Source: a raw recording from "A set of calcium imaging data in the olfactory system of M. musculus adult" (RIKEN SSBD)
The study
Two-photon GCaMP imaging in living adult mice of sensory neuron cell bodies, their axon terminals in glomeruli, and mitral/tufted cells, comparing activity during nasal airflow and during odors at several dilutions.

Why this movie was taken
It is one trial of an odor series in a tracheotomized mouse under artificial sniffing (one cycle per 0.6 s, inferred). GCaMP3 reports calcium in mitral/tufted cells, inferred to be dendrites in glomeruli. The odor is octylamine 1:100 (inferred from the file label), given for 12 s; onset near 55 s is inferred from signal timing in sampled trials, not recorded. Both panels show the same 262 x 24 µm strip, 0.66 µm per pixel. Top: fluorescence, lightly smoothed. Bottom: dF/F against the 48-53 s mean, blurred 4 µm: black no change, red to yellow to white increases, blue to cyan decreases. 310 frames, 0.090 s apart, each the mean of 3 scans, cover 48.0-75.9 s of an 81 s recording. There is no motion or bleaching correction and detector offset is not subtracted, so movement, focus drift or bleaching can also alter the colors. No individual structure is labeled.

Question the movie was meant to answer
Does the mitral/tufted signal change around the odor exposure, and if so where, when and in which direction?

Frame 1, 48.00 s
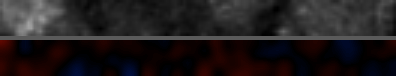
Mitral and tufted cells are the output neurons of the olfactory bulb. In the mouse, each typically sends one apical dendrite into a single glomerulus, where its tuft receives glutamate from sensory axons that share one odorant receptor. Periglomerular and short-axon cells shape that input, and granule cells inhibit the lateral dendrites, so an odor can excite some glomerular outputs and suppress others. GCaMP3 reports the calcium that enters these dendrites with spikes and synaptic input; it is slow, so it will smooth individual spikes. Artificial sniffing through the tracheotomized nose fixes the airflow, which can itself drive sensory neurons mechanically, and octylamine will then be added to that ongoing rhythm.

The cells are now in their pre-odor state. One end of the strip holds a brightly fluorescent neuropil patch, probably the tuft of one glomerulus, and dimmer patches are separated by darker gaps that may be periglomerular borders or vessels. Resting brightness reflects sensor expression and focal depth as well as calcium, so the bright patch need not be more active. Relative to baseline, small weak increases and decreases are scattered without following these patches, which fits noise plus perhaps ongoing activity; no glomerulus-wide response is present.

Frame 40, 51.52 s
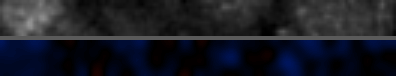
The mitral/tufted dendrites are already being driven weakly, in step with the airflow, before any odor arrives. In the bright, probably glomerular patch, GCaMP3 fluorescence swings by about 5% every 0.6 s, cresting near 48.7, 49.3, 49.9, 50.5 and 51.2 s, and the dimmer middle neuropil follows in phase at about 3%. The far end shows no such rhythm. The period matches the inferred artificial sniff, and in three repeat trials the crests fall within 0.1 s of the same recording time, as a pump would time them and free breathing would not.

In other work nasal airflow alone excites sensory axons in about half of glomeruli, with a strength that depends on the receptor (PMC13116878). The patch and middle therefore probably receive glutamate with each puff, while the far end's sensory axons may be insensitive to airflow; trace odors in the air could act similarly. A laser change would have included the far end, and sideways movement stays below about half a micrometre, though a small rhythmic change of depth cannot be fully excluded.

The troughs are not evidence of inhibition, because baseline is the mean of this same period. No sustained response has begun.

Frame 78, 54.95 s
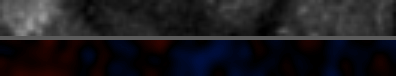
The mitral/tufted dendrites are still following the airflow, now with a slower swing beneath the rhythm in one territory. In the bright, probably glomerular patch, GCaMP3 fluorescence keeps cresting every 0.5-0.6 s, near 52.3, 53.0, 53.5 and 54.1 s. Its troughs deepen to about 9% below baseline between 52.0 and 53.2 s, and then one crest reaches 14% above baseline at 53.51 s, the largest pre-odor event. The middle neuropil keeps its smaller swings in phase. The far end lacks the rhythm and drifts only a few percent, slightly up around 52.3-53.2 s and slightly down by 54 s.

Each puff of air probably brings a small volley of sensory glutamate to the patch, and spontaneous changes in sensory firing or local inhibition could make successive volleys larger or smaller. A brief coincidence of sensory and intrinsic activity would explain the single large crest.

The far end's opposite slow drift argues against bleaching or a laser change as the sole cause, but it is small enough to be noise.

By 54.95 s the patch is within its earlier swings, so this is not yet an odor response.

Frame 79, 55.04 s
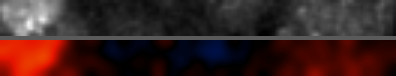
The mitral/tufted dendrites in the bright, probably glomerular patch have now abruptly taken up calcium. Within one 0.09 s frame, GCaMP3 fluorescence jumps across the whole patch, far above its earlier swings, and the increase stops near the patch's edge. The patch keeps its shape and position and the adjacent middle stays near or slightly below baseline, so a laser change is unlikely and movement is a poor explanation.

So fast and uniform a rise suggests a synchronized burst: sensory axons sharing one receptor probably release glutamate together, and dendritic coupling and spillover recruit sister cells. The timing suits octylamine arriving with a sniff, but odor onset was itself inferred from such signals, so it is not independent proof.

The far-end neuropil also rises weakly and broadly, perhaps a less sensitive glomerulus joining in, although it fluctuated before. The middle's slight dip predates this rise, so it does not show odor-evoked inhibition.

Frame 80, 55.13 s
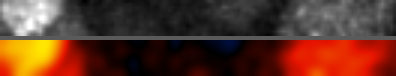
The mitral/tufted dendrites at the far end have now joined the burst: their GCaMP3 signal climbs from a weak rise to a strong, broad one within a single frame, with a fairly sharp border toward the silent middle. This supports reading the earlier faint rise there as the start of a response rather than another fluctuation. The bright patch is still loading calcium and remains ahead.

Two separated territories rising about one frame apart suggest that two glomeruli are driven by the same inhalation. The later one may have a less sensitive receptor, receive odor later in the nose, or reach threshold more slowly; GCaMP3's nonlinearity could also exaggerate the lag.

A dim fringe beside the bright patch brightens too, wider than the display blur alone would produce. It may be a neighbouring part of that tuft or out-of-focus glow. The middle's weak dips shrink toward baseline, so no suppression accompanies this excitation yet.

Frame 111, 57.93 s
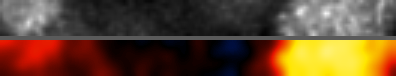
The two probable glomerular outputs are now being driven once per sniff on top of a strong odor response, and they adapt at different rates. GCaMP3 signal in the bright patch reaches its highest crests, near +88%, already at 55.31 and 55.86 s, then crests at 56.40, 57.03 and 57.66 s, each lower than the last, with deep troughs between. The far-end mitral/tufted dendrites overtake the patch's first crest by 55.40 s, peak near +104% at 56.04 s, and show shallower crests at 56.58, 57.30 and 57.84 s. Averaged over a sniff, the patch falls from about 77% to 34% by 58 s, while the far end falls only from about 98% to 76%. The patch is in a trough at 57.93 s, which exaggerates its loss.

Each inhalation probably delivers a volley of sensory glutamate. The far end crests roughly 0.2 s after the patch, so the two may be recruited at different sniff phases through later odor arrival, weaker input or delayed disinhibition. Its larger dF/F partly reflects a dimmer resting state but weakens the idea of a less sensitive receptor. Receptor adaptation is a leading explanation for the decline, since habituation of these outputs to prolonged odor has been traced mainly to the periphery (PMC4585128); inhibition by periglomerular and granule cells could add to it.

The dim fringe peaks with the patch but loses its increase faster, so it may be a separate territory. The middle rises a few percent, still in step with the patch.

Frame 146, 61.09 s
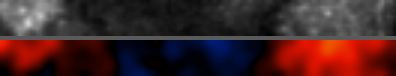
Both glomerular outputs keep losing excitation while octylamine is probably still flowing, and each continues to pulse once per sniff. The far-end mitral/tufted dendrites step down steadily, with GCaMP3 crests of 76% at 58.47 s, 64% at 59.02 s, 52% at 59.74 s, 47% at 60.28 s and 36% at 60.82 s, one bright spot retaining more calcium. The bright patch crests about 0.2 s earlier each time, at 58.29, 58.84, 59.47, 60.10 and 60.64 s. Its average falls more slowly now, and its crests first shrink from 47% to 29% and then recover to 40% at 60.64 s.

Because the rhythm persists as its mean falls, each inhalation probably still brings a sensory volley but a weaker one. Receptor adaptation, less transmitter release or growing inhibition could do this. The uneven crests in the patch suggest that its drive or its inhibition varies from sniff to sniff.

The middle stays slightly raised until about 59.5 s, then slips below baseline by 61.09 s, most in the part nearer the far end. Lateral inhibition or a loss of airflow-driven input could explain that. It is only about 5% deep, and that part of the middle would also dim with a sub-micrometre sideways drift.

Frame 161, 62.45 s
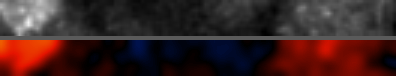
Each sniff is still re-exciting both territories, but the two now pulse nearly in opposition. GCaMP3 signal in the bright patch's mitral/tufted dendrites crests at 61.27 and 61.82 s, sinks to baseline by 62.18 s, then climbs over three frames to about 26% by 62.45 s across almost the whole patch, stopping at its border as it did at odor onset. The far end crests at 61.55 and 62.18 s, when the patch is near its troughs, and sinks to 13% at 62.45 s, its weakest since onset.

The rise at 62.45 s therefore continues the 0.6 s series rather than re-igniting a failed response, and sensory volleys timed by inhalation remain the simplest cause. The far end's lag behind the patch has grown from about 0.2 s to about 0.3 s, roughly half a cycle. As its drive weakens, its dendrites may need longer to reach threshold, or inhibition may delay them. Movement that merely traded brightness between the two ends should have kept a fixed timing, so the changing lag favors neural activity.

The middle stays weakly below baseline and does not deepen as the patch rises, giving no support to lateral inhibition driven by the patch.

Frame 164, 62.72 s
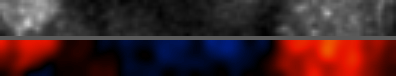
The far-end mitral/tufted dendrites are being re-excited later in the same sniff cycle in which the bright patch's pulse is subsiding. Their GCaMP3 signal edges up from 13% at 62.45 s and reaches about 25% by 62.72 s across most of the territory, strongest at the spot that earlier retained calcium. The patch holds near 27% until 62.54 s, then falls to 14%.

Patch first and far end second is the order seen at odor onset and in the intervening cycles, with the lag now about two to three frames. One inhalation probably drives both, the far end later because odor reaches its sensory neurons later, its input is weaker or early inhibition holds it back. The far end's fine spots brighten in proportion to their surroundings and stay in place, so this looks like calcium entry rather than a change of focus.

The middle sinks by a percent or two as the far end rises. It has been dipping and recovering at each sniff in step with the patch, so weakening airflow-phased input explains this better than lateral inhibition from the far end.

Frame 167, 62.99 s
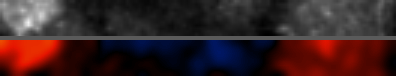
The next sniff is driving the mitral/tufted dendrites in the bright patch again while the far end's pulse fades. The patch's GCaMP3 signal bottoms at 9% at 62.81 s, then climbs in two steps to 23% by 62.99 s across nearly the whole territory. The rise comes about 0.55 s after the previous one, in line with a fresh volley of sensory glutamate at each inhalation.

The far end passes its crest at 62.72 s and falls to about 13% by 62.99 s. A loss of this size within about 0.3 s is compatible with calcium clearing between bursts: in beating heart cells GCaMP3 fluorescence decayed in about 0.2 s (PMC4630588). The two outputs are out of phase but keep the same period, so each inhalation probably recruits them in sequence. Delayed inhibition or reciprocal inhibition between their circuits could sharpen the alternation, but neither is reported here.

The middle stays weakly below baseline without deepening, so inhibition there is still unsupported.

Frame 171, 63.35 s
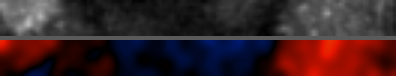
The two probable glomeruli complete another sniff cycle in opposite phase. GCaMP3 signal in the bright patch's mitral/tufted dendrites crests at 27% at 63.08 s, about 0.55 s after its previous crest, and falls to 8% by 63.35 s. The far end is weakest, near 9%, at that crest and recovers steadily to 20% by 63.35 s, about 0.6 s after its own last crest. Each inhalation probably drives the two at different phases, with odor clearance, falling transmitter release or inhibition ending each pulse.

The patch's fall over about 0.3 s is near the speed at which GCaMP3 can follow falling calcium (PMC4630588), so firing there probably drops sharply between volleys. Its lower margin weakens more than its interior and approaches baseline, perhaps because dendrites at the edge adapt more.

The middle's weak dip shrinks at the patch's crest and returns as the patch falls, so it shares the patch's rhythm. That is the reverse of patch-driven lateral inhibition and fits airflow-phased input to both.

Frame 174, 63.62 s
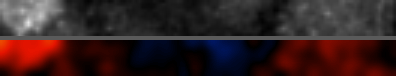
The mitral/tufted dendrites in the bright patch are being driven by the next sniff while the far end fades again. The patch's GCaMP3 signal is at its trough through 63.44 s, near 8%, then climbs over two frames to 20% at 63.62 s across nearly the whole territory, its lower margin recovering last. The regular spacing, about 0.55-0.6 s from crest to crest, fits sensory axons releasing glutamate once per artificial sniff.

The far end declines from 63.35 s to about 9% but stays above baseline, so some sustained calcium probably persists beneath the rhythm. Its fall begins before the patch rises, so inhibition triggered by this new pulse cannot have started it.

The same rhythm falls within about 0.1 s of the same recording time in three repeat trials. A pump-timed nasal airflow would do that, whereas a tracheotomized mouse breathing independently should drift, so breathing movement is an unlikely source.

The middle's weak dip shrinks as the patch rises, again contrary to patch-driven lateral inhibition.

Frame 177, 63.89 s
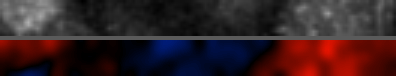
The two probable glomeruli alternate again within one sniff cycle. GCaMP3 signal in the bright patch's mitral/tufted dendrites crests at 63.62 s, eases to 13% by 63.80 s and reaches 6% at 63.89 s, with its lower margin sinking slightly below baseline. The far end is lowest at 63.71 s and climbs through 10% at 63.80 s to 17% at 63.89 s.

The patch takes about three frames to lose its pulse, as in the preceding cycles, which calcium clearance and GCaMP3 can follow when firing stops. The far end's fine spots brighten in place along with their surroundings, as expected if its dendrites are loading calcium. Sniff-timed drive at two different phases therefore explains the exchange without requiring the tissue to tilt.

The patch interior and far end both remain above baseline, which still suggests a sustained odor-period component. The middle's dip deepens slightly by 63.80 s, before the far end has risen much, so inhibition triggered by that rise is an unlikely cause.

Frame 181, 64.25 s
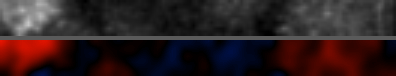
The mitral/tufted dendrites in the bright patch enter another sniff cycle as the far end fades, with both turning around together. GCaMP3 signal in the patch reaches its trough, 1%, at 63.98 s, just as the far end crests at 19%; the patch then climbs over three frames to 15% by 64.25 s, about 0.6 s after its last crest, while the far end declines to 7%.

The near-mirror timing reflects a far-end lag of about half a sniff, since both territories keep the same 0.6 s period. Out-of-phase sensory drive is the simplest explanation; mutual inhibition could sharpen it. Each pulse is far smaller and slower to rise than the jump at odor onset, as expected if adapted sensory neurons deliver weaker volleys.

At its trough the patch is close to baseline, with its lower margin below, so little sustained excitation now remains there between sniffs. The far end still stays raised across most of its territory. The middle's dip shrinks as the patch rises, again not what patch-driven lateral inhibition predicts.

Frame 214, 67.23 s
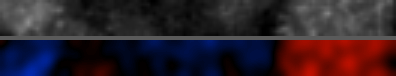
The mitral/tufted dendrites have nearly exhausted their odor response in both territories, and then, as octylamine probably ends near 67 s, the two outputs separate. GCaMP3 signal in the bright patch still crests about every 0.6 s but only at 3-15%, with troughs slightly below baseline. The far end crests in opposite phase at 8-13%, averaging only about 5% above baseline by 65-66.8 s. From about 67.0 s this exchange stops: the patch falls below baseline across nearly its whole territory, to -9% at 67.23 s, while the far end rises to 16%, its highest since about 64 s.

Receptor adaptation probably explains the long decline. The opposite changes then begin together at about the time the odor should stop, about 12 s after response onset, so odor removal is a likely trigger. The patch may lose its remaining odor-driven input while the far end starts an offset or rebound response. The same split appears near 67 s in three repeat trials, so random drift is unlikely.

The middle is at its lowest, about 5-8% below baseline, around 65-66.3 s, and begins to recover by 67.23 s. Tonic inhibition or reduced airflow-driven input could do this. It recurs in the repeats, so noise is unlikely, though a small reproducible drift could contribute.

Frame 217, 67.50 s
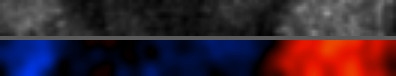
The far-end mitral/tufted dendrites are still loading calcium, so the rise seen at 67.23 s was only the start of a larger response. Their GCaMP3 signal climbs from 16% to 27% across nearly the whole territory over three frames, in strong and weak parts alike, with no sign of leveling off. This shared rise fits sister dendrites, probably in one glomerulus, being recruited together.

The bright patch sinks from 9% to 14% below baseline, most along its lower part. Both ends therefore drift steadily in opposite directions instead of alternating within a sniff. The far end's fine spots keep their places and brighten along with their surroundings, which favors real calcium entry.

If octylamine has just ended, release from odor-evoked inhibition could produce an offset response, a mechanism proposed for OFF responses in mitral and tufted dendrites of other mice (PMC13066794). Sensory neurons recovering from strong adaptation while some odor remains could also do it. The patch may be losing sensory drive from adapted axons. The middle's dip does not clearly deepen, so lateral inhibition from this response is unsupported.

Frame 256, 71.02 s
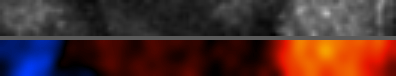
The far-end mitral/tufted dendrites build and hold a strong response after octylamine has probably ended, while those in the bright patch fall below their resting level. Far-end GCaMP3 signal climbs to about 60-65% at 68.3-69.0 s, then eases to about 42% by 71.02 s. Small crests of a few percent continue every 0.6 s, so firing is probably still shaped by each sniff. A slow sensor alone would not hold calcium for seconds. An OFF response by release from inhibition would fit, as would sensory neurons recovering their responsiveness while residual octylamine lingers.

The patch drops to about 20% below baseline by 68.9 s and is still 14% below at 71.02 s, and its sniff rhythm almost disappears. Before odor it pulsed with each puff, so the loss of both level and rhythm suggests that its ongoing airflow-driven input has been silenced. Adapted sensory axons would do this, and suppressed mitral/tufted calcium usually accompanies reduced glutamate input in other work (PMC8059884); inhibition is an alternative. Three repeat trials show the same opposite changes, and the tissue shifts by well under a micrometre, so a focus artifact is unlikely to be the main cause.

The middle climbs back to weakly above baseline and its sniff rhythm strengthens again, so the airflow is still acting. This occurs while the far end remains active, against inhibition from there.

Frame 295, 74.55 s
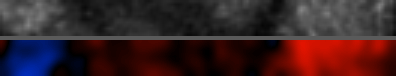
The far-end mitral/tufted dendrites are winding down their late response sniff by sniff, while those in the bright patch remain suppressed. Far-end GCaMP3 signal crests every 0.6 s, from 51% at 71.30 s through 45% at 72.47 s and 40% at 73.01 s to 36% at 74.19 s, with troughs falling to 20% by 74.55 s. Its margin and core lose similar fractions of their increase, so the whole territory tapers together. The decline is much slower than the sensor's own decay, so firing probably tapers as lingering odor clears, sensory drive fades or rebound excitability subsides.

The patch stays 8-19% below baseline, with only small sniff-timed upswings, the highest at 74.46 s. Lasting loss of sensory drive or continuing inhibition would fit. Its weak rhythm shows that the airflow still reaches it slightly. The far end's spots dim in proportion to their surroundings, so they give no separate evidence of a focus change.

The middle stays weakly above baseline, still pulsing with each sniff, and does not fall with the far end, so light spreading from there does not explain it.

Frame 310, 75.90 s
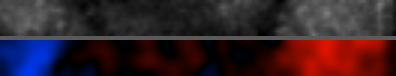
The far-end mitral/tufted dendrites stay excited to the end of the movie, about nine seconds after octylamine probably stopped, and keep pulsing with each sniff. Their GCaMP3 signal crests near 29% at 74.91 s and 28% at 75.45 s and falls to 15-18% in the troughs between and after, while the mean continues its slow decline. Lingering odor or an OFF response remains likely; odor-specific glomerular activity in mitral and tufted dendrites can outlast odor by several seconds in other mice (PMC13066794).

The bright patch stays about 13-18% below baseline with little rhythm, so its resting drive has not returned. Its slow level does not mirror the far end's pulses. The middle pulses weakly above baseline, without inhibition.

Overall, near-synchronous excitation of two probable glomeruli at inferred odor onset is the firmest result, followed by sniff-locked pulsing that fades with adaptation. Near inferred odor end the two split, with prolonged late activity at the far end and suppression of the patch. These events recur at nearly the same times in three repeat octylamine trials, which makes chance drift an unlikely explanation, although the cause of the late split is not reported by the signal.

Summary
Mitral/tufted dendrites receive sensory glutamate in glomeruli, and local inhibition shapes their output. GCaMP3 reports the resulting calcium with some delay. Before about 55 s, the bright, probably glomerular patch and the middle already pulsed weakly, by about 5% and 3%, every 0.6 s, while the far end did not. This probably reflects airflow-driven input. At 55.04 s calcium jumped across the patch; the far-end territory rose weakly then and strongly by 55.13 s. Shared inhaled odor probably drove both.

Both responses then pulsed once per sniff while fading. The patch crested near +88% at 55.3 and 55.9 s, the far end near +104% at 56.0 s, and by 65-67 s both were almost back to baseline, probably through receptor adaptation. The far end lagged the patch by about 0.2 s at first and by about 0.3 s later, so the two came to alternate. The middle rose a few percent, then dipped by about 5-8%.

Near inferred odor end, at about 67 s, the two split. The far end rose again to about 60-65% by 68.3-69.0 s and was still raised at 75.90 s. The patch fell to about 20% below baseline and nearly lost its rhythm. The middle recovered, and its rhythm strengthened.

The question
Yes, with the cause partly open. The mitral/tufted signal increases at inferred odor onset: 55.04 and 55.13 s show two separated territories rising far above pre-odor swings, and 57.93 s shows the far end still strongly raised. The far end rises a second time from 67.23 s and remains elevated at 75.90 s.

Decreases also occur. The patch, excited at 62.99 s, is below baseline at 67.23 and 75.90 s, and the middle is weakly reduced at 62.99 and 67.23 s. The patch's decrease is the firmer one, because it recurs at 15-18% in three repeat trials and the tissue shifts by less than about half a micrometre. The middle's dip also recurs, but a small repeatable drift could contribute. Reduced sensory input or inhibition could explain either. Odor onset was inferred from the signal, and no air-only trial was compared, so the movie cannot by itself prove that octylamine caused the changes.

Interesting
1. The far end surges again from about 67 s, just as the odor should end, in this trial and three repeats. Dendrites there may give an OFF response by release from inhibition, as proposed in other mice (PMC13066794), or respond as sensory neurons recover while odor lingers. I am confident calcium rose, but unsure why. Recording odor concentration, varying odor duration and imaging sensory terminals in the same glomerulus would separate these.

2. Patch and far end pulse at the sniff period but at different phases, and the far end's lag grows as its response fades. Glomeruli may be recruited at different sniff phases or inhibit one another. I am confident that the rhythm follows the apparatus, because its timing repeats within about 0.1 s between trials and the growing lag does not fit movement. Recording airflow, changing sniff rate and blocking GABA receptors would test the mechanism.

3. After odor the patch loses both its resting level and its airflow rhythm while the middle keeps pulsing. Its sensory axons may be too adapted to respond to airflow; suppressed mitral/tufted calcium usually accompanies reduced glutamate in other work (PMC8059884). Confidence in the decrease is high, in the cause low to moderate. Imaging glutamate at these dendrites during air puffs before and after odor would test it.

